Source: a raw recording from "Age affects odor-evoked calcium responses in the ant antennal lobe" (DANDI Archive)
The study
The authors use volumetric two-photon calcium imaging of the antennal lobe in living clonal raider ants (Ooceraea biroi), giving general odorants or alarm pheromones at 3% or 48%, to ask whether odour coding differs between young, nurse-like ants (about two weeks) and older, forager-like ants (about two months).

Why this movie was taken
It is one of many recordings made for that comparison, not chosen for what it shows. A 61-day-old worker (clonal line B; ie1-DsRed, ObirOrco-QF2, 15xQUAS-GCaMP6s) is given 48% 4-methyl-3-heptanone, an alarm pheromone, triggered from 2.4 to 7.4 s. GCaMP6s reports calcium in Orco-positive olfactory sensory axons in the glomeruli. Right antennal lobe; up is lateral, right is anterior, though the picture may be rotated or mirrored. Top row: mean of 4 planes 25-70 µm deep; bottom row: mean of 4 planes 85-130 µm deep; other planes are missed. Left: fluorescence, contrast set separately for each row. Right: dF/F against the first 3 volumes (dark grey no change, brighter a rise, black a fall). 40 volumes, 1.21 s apart, 0 to 47.18 s; 0.385 µm per pixel. Aligned in x and y only: depth motion can cause flicker or lobe-wide mottling, and bleaching, which is uncorrected, slow dimming.

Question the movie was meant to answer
Does calcium in the glomeruli of this older ant change around the pheromone stimulus, and if so where, when and in which direction?

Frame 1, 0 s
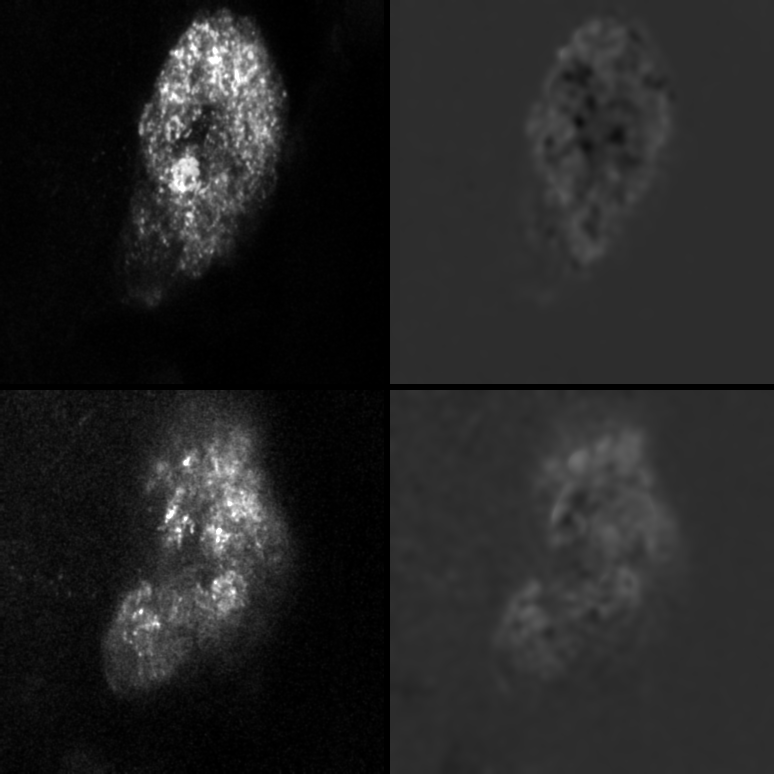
The ant's antennal lobe is the first relay for smell. Olfactory sensory neurons in the antenna send axons here, and in insects generally, axons sharing a receptor converge on the same glomerulus, where they contact projection neurons and local interneurons. An odorant opens the receptor-Orco channels in the antenna, spikes travel down the axons, and calcium enters their terminals. GCaMP6s reports that input, not the output of the lobe. Clonal raider ants have roughly 500 glomeruli, and earlier work in this species found that alarm pheromones activate only a small subset, so the question is whether 4-methyl-3-heptanone drives a few glomeruli or many in this old, forager-like worker.

At present the lobe is at rest, before the stimulus. The axon terminals already fluoresce, packed densely through the superficial lobe around a dimmer core, which probably holds less sensory neuropil, with one compact, brighter glomerulus beside it. Deeper, the terminals form separate clusters, including a large, dimmer rounded one toward the presumed medial end. Resting brightness mixes indicator amount, axon density and basal calcium, so it does not rank activity. The dF/F is weak, diffuse and mottled; because this volume belongs to its own baseline, small depth shifts or early bleaching explain that better than spontaneous firing.

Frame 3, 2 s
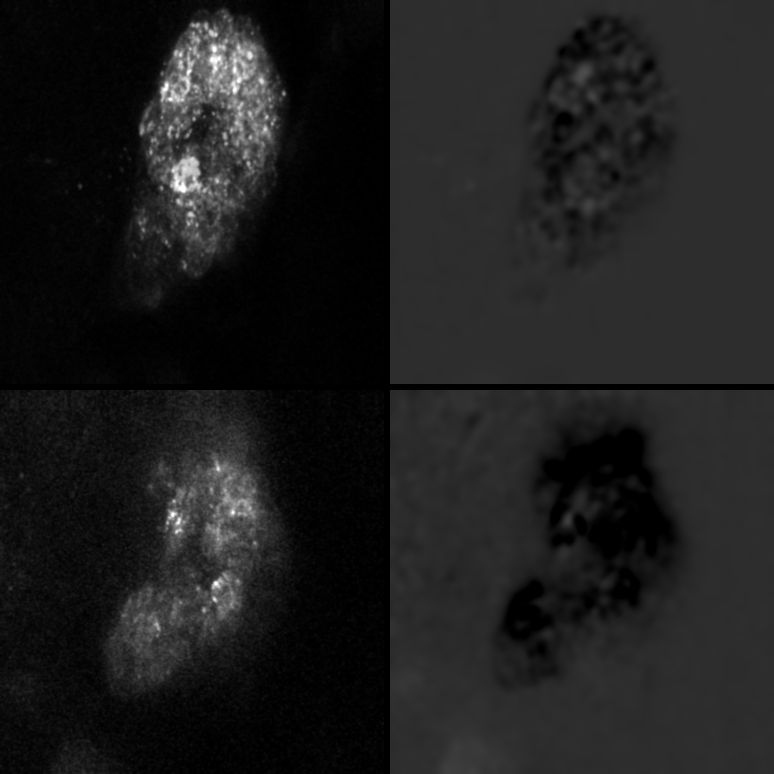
The deep antennal lobe most likely moved out of the sampled planes just as the pheromone valve was triggered, so this is not yet an odour response. Fluorescence holds steady from 0 to 1 s, then drops in one volume across nearly all the deep clusters. Several bright axon puncta disappear, including those in the rounded medial cluster, while its outline remains and a few neighbouring puncta persist. The superficial terminals keep their pattern, with only slight mottled dimming.

Inhibition would lower calcium in the same terminals without changing which ones are in view, and GCaMP6s decays slowly, so such an abrupt, broad loss fits tissue displacement better, although some real calcium fall cannot be excluded. The ant may have moved its head or antennal muscles, or the air pulse may have nudged it; neither is visible here. No glomerulus shows a clear rise.

This dim volume also belongs to the baseline, which explains much of the weak deep rise at 0 s better than the bleaching I suggested, and could exaggerate later deep increases.

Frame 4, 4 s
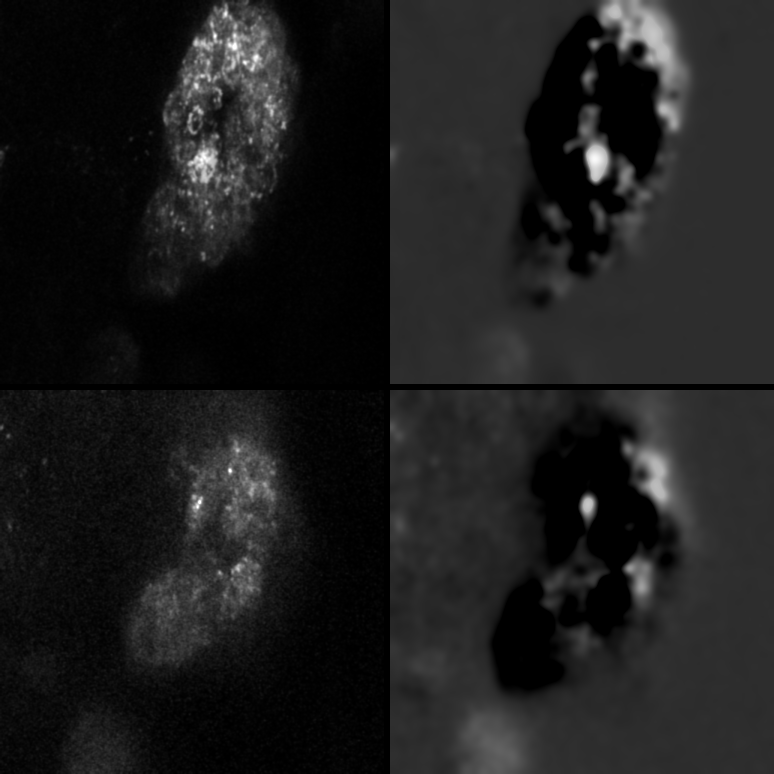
The whole antennal lobe has been carried toward its anterior-lateral side, probably by a head, antennal or brain movement while the pheromone valve is open. Superficial and deep terminals shift together by roughly 10 µm, and the alignment has not removed it. The bright compact glomerulus keeps its form and shows no obvious brightening, so the strong dF/F spot marks where it now lies rather than a proven calcium rise. The brightest deep axon cluster does the same, and the rises along the leading edge and losses behind it fit moving tissue.

The lobe also moved in depth. Ring-like outlines, probably axons lining glomerular rims, come into view superficially, and a faint rounded structure beyond the medial end, seen before only in the deep planes, now appears in the shallow ones. This supports the displacement I inferred at 2 s. Pheromone-driven calcium could be hidden here, but no response can be assigned. Whether the alarm signal or the air pulse provoked the movement is unknown.

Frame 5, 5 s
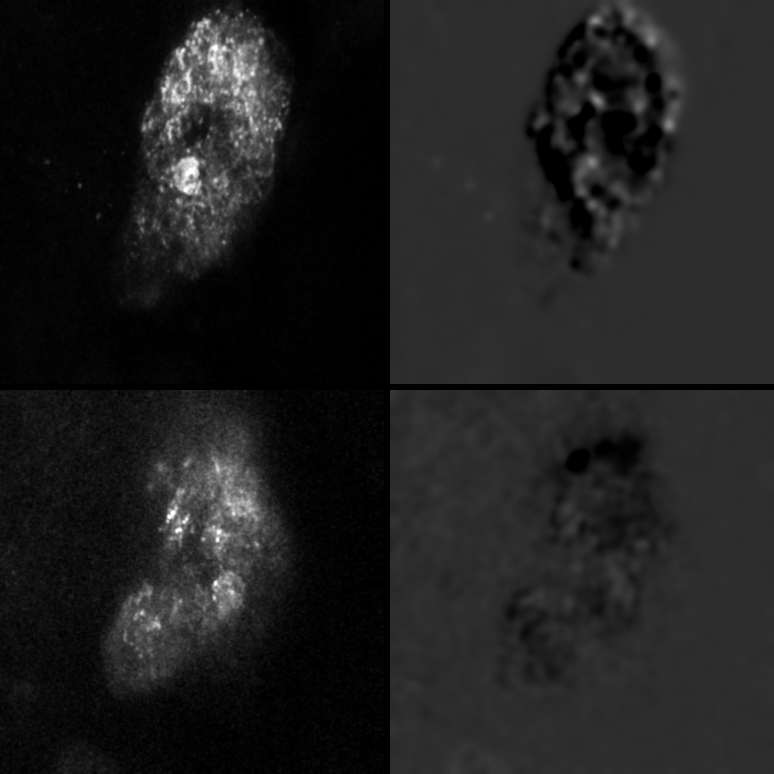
The antennal lobe has sprung back almost to its starting position while the pheromone valve is still open, so the movement was a brief, reversible jolt. Superficial and deep terminals return together, the bright compact glomerulus with them. The puncta in the rounded medial cluster, missing at 2 and 4 s, are visible again, and the deep terminals regain about four-fifths of their starting brightness; the deep dF/F looks nearer to zero than that because the dim 2 s volume lowers its baseline. The returning pattern favours displacement over inhibition for the earlier deep loss. The strong rises at 4 s vanished within one volume, faster than GCaMP6s would be expected to clear a large calcium signal.

The return is incomplete: superficial axons still show fine paired gains and losses, with gains along the anterior-lateral rim and losses opposite, and the deep lobe's lateral end stays dimmer, at about two-thirds of its start, probably tissue still out of plane. No whole glomerulus rises clearly, including the bright one. With tissue nearly realigned, a strong, widespread input looks unlikely so far, but a weak or sparse response, or one outside these planes, remains possible.

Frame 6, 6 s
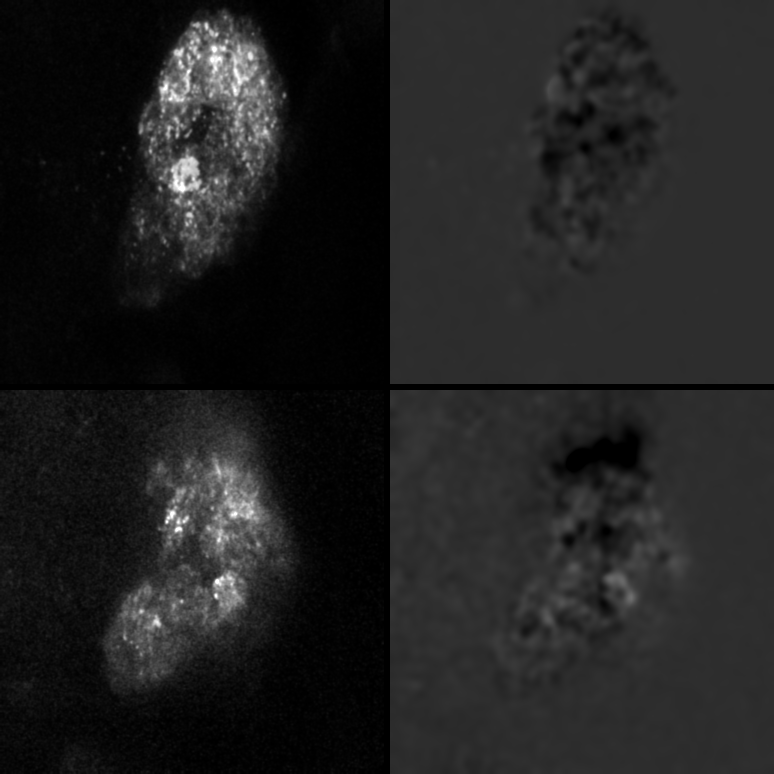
One deep glomerulus, the compact anterior one near the medial cluster, begins to brighten while the valve is still open, and this is probably the start of a sparse pheromone response. Its rim rises first, its lateral part to about 20% above the first two volumes, while the axons around it stay slightly below theirs. The lobe is not yet fully settled in depth, so this recording alone could not separate calcium from displaced tissue. In another recording of this same ant given the same pheromone, however, the lobe did not jolt, and the matching glomerulus began to rise at the same time.

The rest of the deep lobe has not settled. Loss at its lateral end has deepened and spread, small losses lie beside the anterior glomerulus, and the bright puncta within the medial cluster have changed, so axons at slightly different depths probably fill these planes.

The superficial lobe has settled almost back into register, and its sensory axons show no widespread response. The paired gains and losses seen at 5 s have mostly faded, leaving weak, mottled dimming, strongest around the sparse core. The bright compact glomerulus keeps its place and shows no clear rise.

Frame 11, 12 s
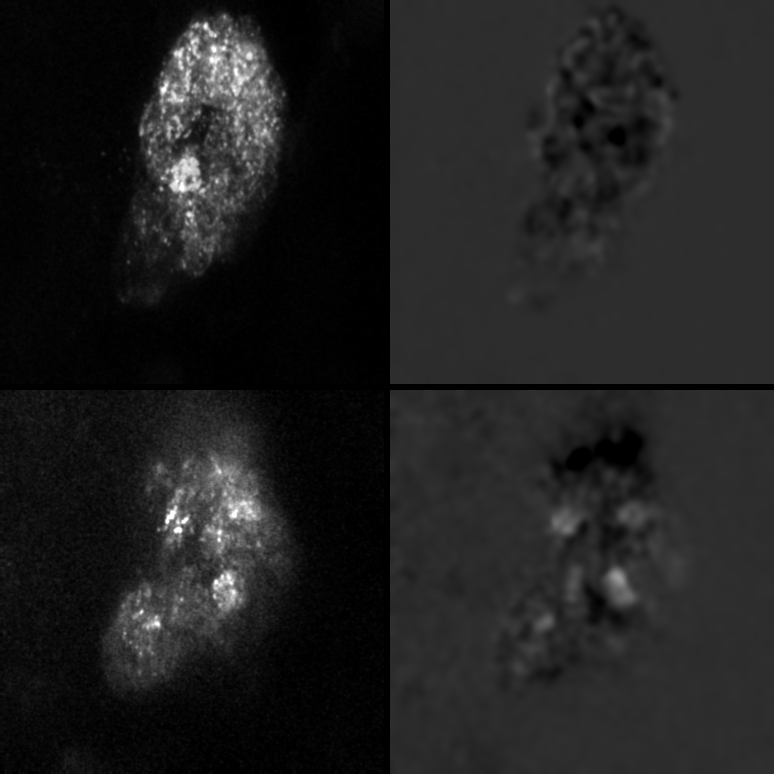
One deep glomerulus, the compact anterior one beside the medial cluster, is very probably responding to the pheromone. Its sensory terminals stay elevated in every volume from 6 to 12 s, and the rise spreads from the rim to most of the glomerulus, which by 12 s is about 35% brighter relative to its surroundings than before the stimulus. Loss at the lobe's lateral end nearly vanishes at 8 s and is strong again by 12 s, while this rise holds throughout, so the glomerulus does not simply follow that motion. In this ant's steadier recording with the same pheromone, the matching glomerulus brightens as a whole over the same seconds, and two other old ants likewise show one strongly rising deep anterior glomerulus.

A persistent loss along one flank here still suggests that part of the pattern is displaced tissue. The gain also strengthens after the valve closed at 7.4 s, as it does in those recordings; lingering odorant or continued firing of the sensory neurons could sustain it. A posterior and a more anterior cluster, lateral to this glomerulus, have also been weakly raised since 7 to 8 s, but the steadier recording shows no comparable rise in them.

The superficial axons show only transient mottling, strongest at 7 s, and the bright compact glomerulus shows no clear rise. Any input detected here is sparse.

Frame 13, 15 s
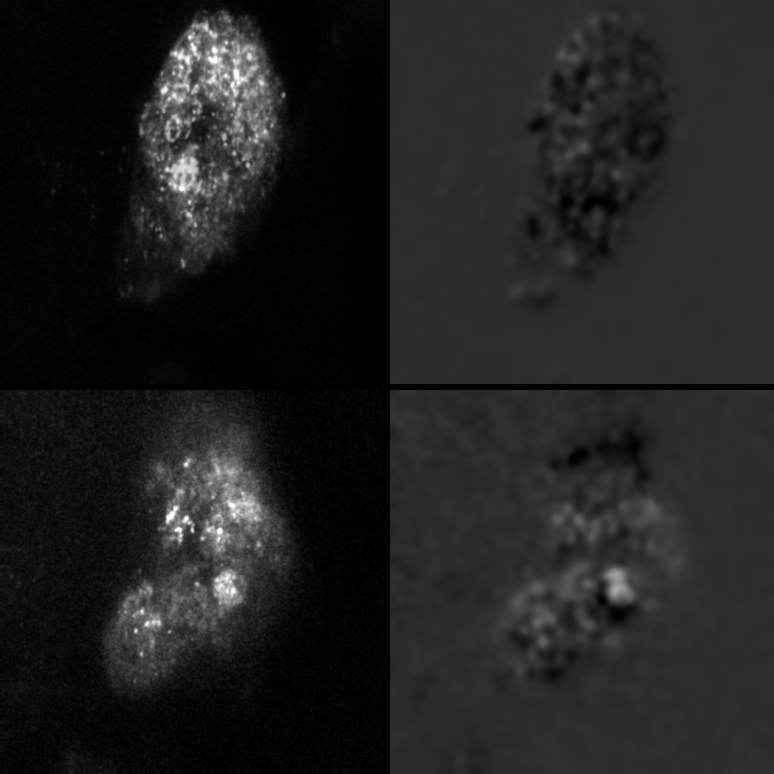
The deep anterior glomerulus is still responding about 7 s after the valve closed. At 15 s its terminals reach their brightest so far, about 20 to 25% above the start as a whole and more in the lateral part, while the axons around them are slightly below their start. The gain gathers into two spots with loss still hugging its medial side, so a small displacement shapes the pattern. GCaMP6s releases calcium within about a second in vitro [PMC5138832], so the plateau needs lingering pheromone or prolonged firing rather than slow indicator. In this ant's steadier recording the matching glomerulus is also still high at this time, which displacement there would not explain.

The lobe as a whole is still shifting slightly in depth. The two lateral clusters stay weakly raised but break into speckles and faint haze while the loss at the lateral end eases, as changing depth predicts. Superficially, a ring of axons, probably a glomerular rim, sharpens beside the core, and patchy losses appear medial to it. No superficial glomerulus shows a clear rise.

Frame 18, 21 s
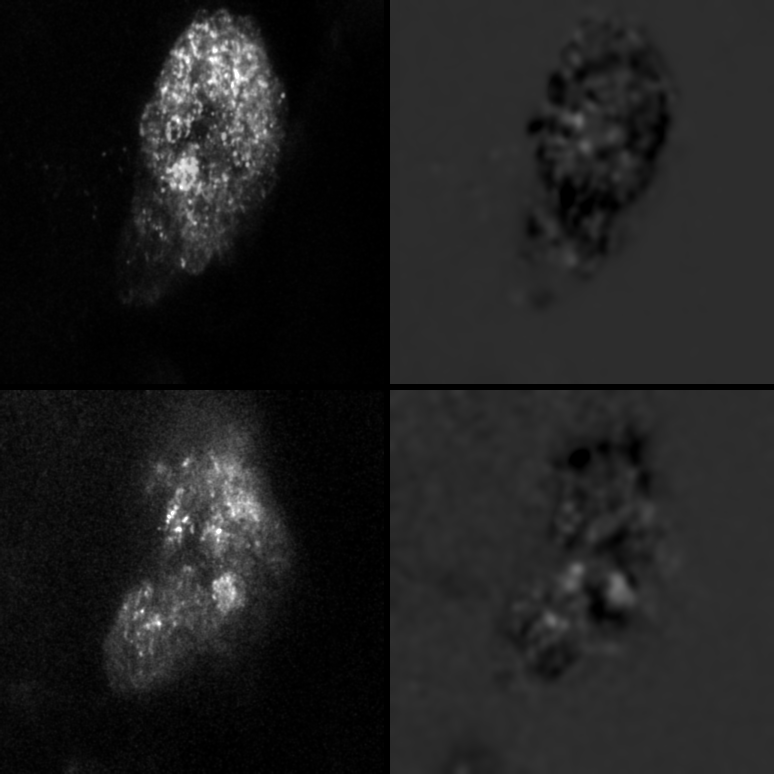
The anterior glomerulus's response begins to decline slowly while the antennal lobe keeps rocking in depth, and no new pheromone response appears 8 to 13 s after the valve closed. The glomerulus dips at 16 s, partly recovers at 17 s and is smaller and weaker by 21 s, yet remains clearly brighter relative to its surroundings than before the stimulus. Its crescent of loss persists along the medial and posterior flank, so displacement distorts the pattern. A gradual decline at the same time in this ant's steadier recording favours fading calcium underneath.

The deep lateral end behaves differently. It switches from loss at 15 s to gain by 16 s, stays raised through 19 s, then returns to strong loss at 21 s. Sensory terminals whose calcium was truly suppressed or driven should not reverse that abruptly under GCaMP6s, so tissue passing through the planes is the better explanation. Its cause, perhaps muscle or pumping movements, is not visible.

Superficial losses ease at 17 s and then deepen, strongest toward the medial part and rim. Depth motion, perhaps with bleaching, fits better than inhibition, and the bright compact glomerulus still shows no clear rise.

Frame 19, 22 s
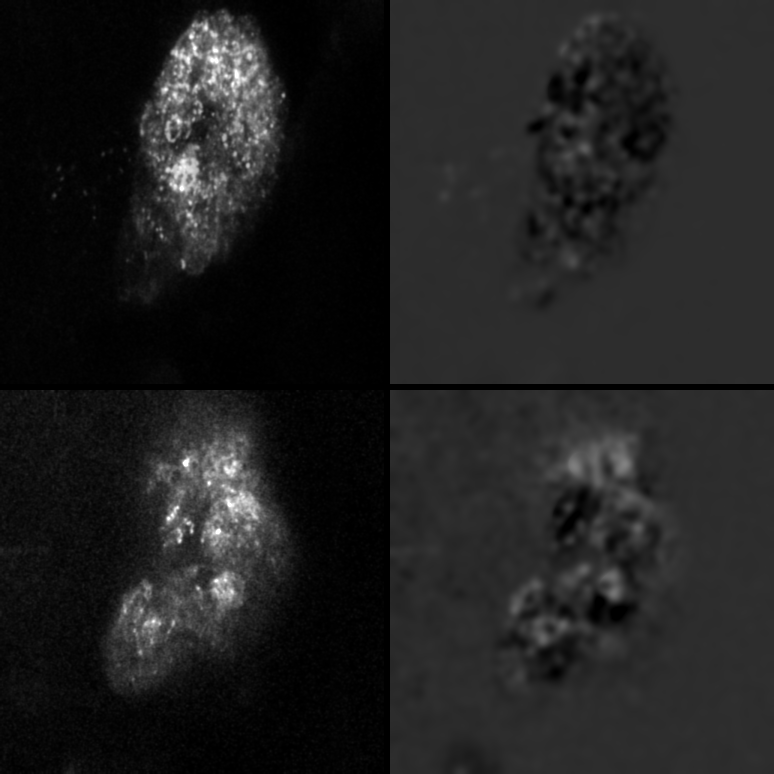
The deep antennal lobe has swung to another depth within one volume, about 15 s after the valve closed, so this is tissue motion rather than a late pheromone response. The lateral end flips from strong loss at 21 s to gain, resolving into separate clusters of sensory terminals that were dim at 21 s. At the same time the bright axon puncta on the posterior side, weakening since 16 s, fall further into loss, and an arc of axons outlines the rounded medial cluster. Gains and losses this closely interleaved, with a changed axon pattern in raw fluorescence, are what different layers entering the planes would produce.

The anterior glomerulus remains raised, about 20% above its surroundings relative to the start, but its gain has become a hook along its lateral part above a sharper medial loss. The swing alters its shape, while its pheromone-driven calcium probably continues to fade.

Superficial terminals change less: medial losses break up and a ring of loss appears anteriorly. The bright compact glomerulus still shows no clear rise.

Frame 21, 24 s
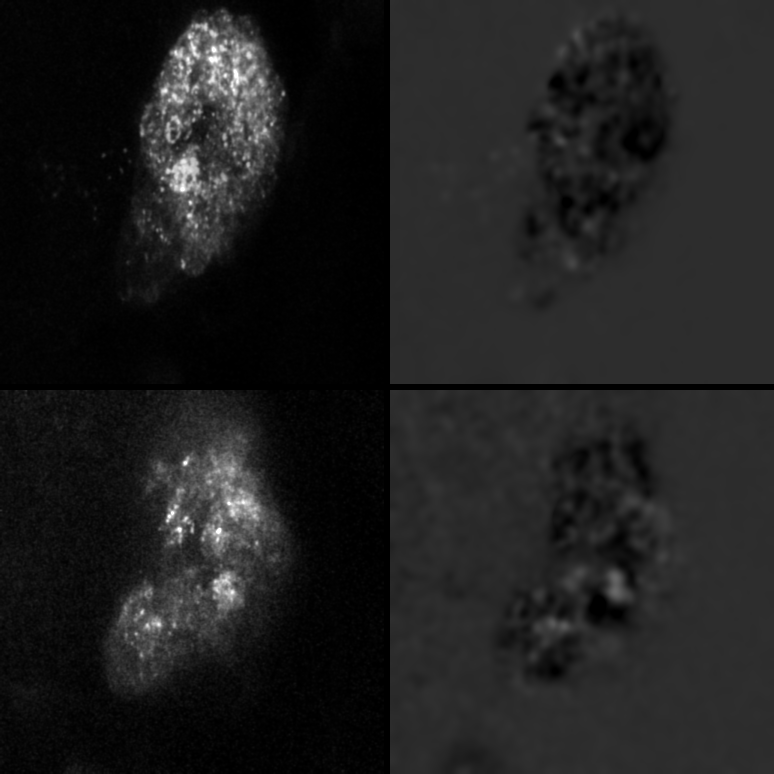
The deep antennal lobe swings back over two volumes, about 17 s after the valve closed, undoing much of the shift seen at 22 s. The gain at the lateral end weakens at 23 s and becomes loss by 24 s, while the clusters of sensory terminals there blur together and the arc around the medial cluster fades. Calcium decay alone could dim the lateral terminals, but would not carry them below baseline within two volumes, so returning depth fits better. The posterior axon puncta do not recover their brightness; only the contrast of their loss softens. Their dimming is therefore not simply part of this rocking, and slow drift or bleaching probably adds to it.

The anterior glomerulus stays brighter than its surroundings through both swings, by 20 to 30% relative to the start, with its medial loss unchanged. That independence from the rocking, with the gradual fading seen in this ant's steadier recording, fits a slowly declining response with some lasting displacement.

Superficially, the anterior ring of loss fills into a glomerulus-sized patch. Inhibition is possible, but one rim-like axon ring near the core also fades, so depth probably contributes. The bright compact glomerulus shows no clear rise.

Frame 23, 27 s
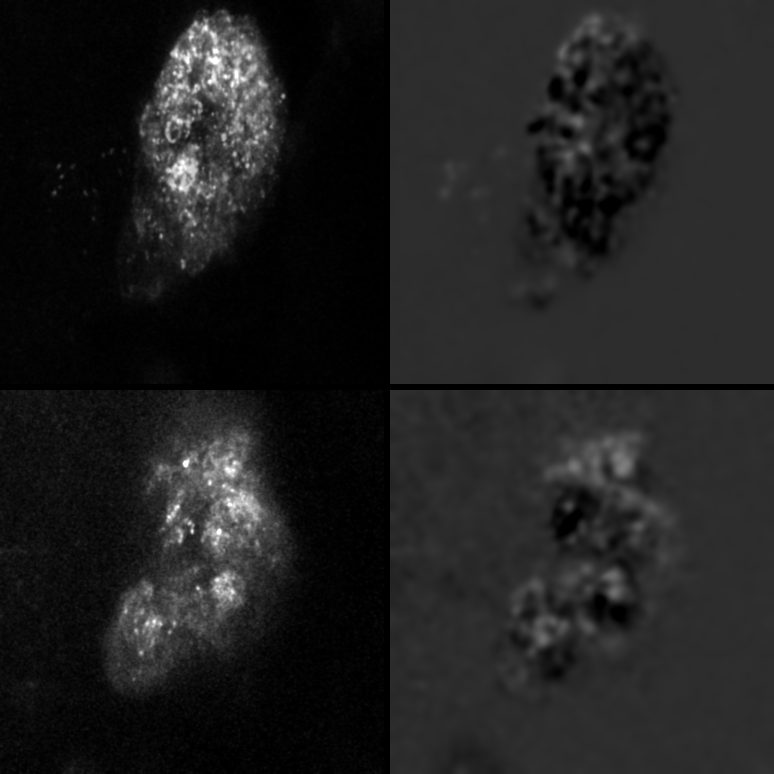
The deep antennal lobe is rocking back to the depth it reached at 22 s, now 18 to 20 s after the valve closed, so this is recurring tissue motion rather than a late alarm-pheromone response. Its lateral end passes from loss at 24 s to weak gain at 25 s and strong gain at 27 s, while a lateral cluster of sensory terminals becomes distinct again and an arc returns around the medial cluster. Delayed calcium entry would be unlikely to reproduce that whole pattern of gains and losses. The posterior axons stay dim and dim slightly further.

The anterior glomerulus breaks into spots as the lobe swings, still with loss medially, but its overall brightness hardly changes and it remains about 20% brighter relative to its surroundings than at the start. The rocking redistributes its signal more than it removes it, as expected if residual pheromone-driven calcium is still present.

Superficially, losses ease at 25 s and are deeper by 27 s, as a second axon ring appears beside the core and different puncta come into view outside the lobe. Changing depth explains this better than inhibition. The bright compact glomerulus shows no clear rise.

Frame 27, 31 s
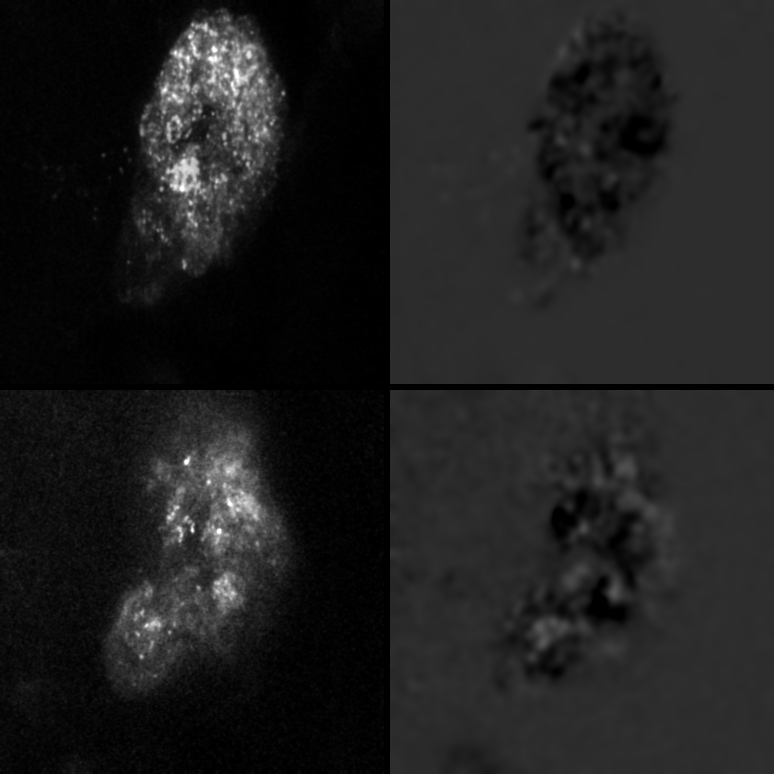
The deep antennal lobe completes another slow shift and then snaps back, about 22 s after the valve closed, which argues against a late pheromone response. Sensory terminals at its lateral end climb from 27 to 29 s, resolving into a filled cluster beside a ring of axons that looks like a glomerular rim, then lose nearly all of that gain by 30 s. GCaMP6s would be expected to clear such a large calcium rise more slowly, and fresh rims entering the planes fit motion.

The superficial axons recover one volume later: their losses stay deep at 30 s and ease at 31 s, as the second axon ring and puncta outside the lobe fade. If planes are scanned from the surface down, one quick jolt during the 30 s volume would explain that lag.

The anterior superficial patch keeps its loss, so local inhibition or lasting displacement both remain possible. The deep anterior glomerulus drops at 29 s, as the lateral gain peaks, and does not recover when the lobe snaps back. Only a thin strip of gain remains beside strong medial loss, but the axons around it have dimmed too, leaving it still about 15% above them relative to the start. Its response is probably waning. The bright compact glomerulus shows no clear rise.

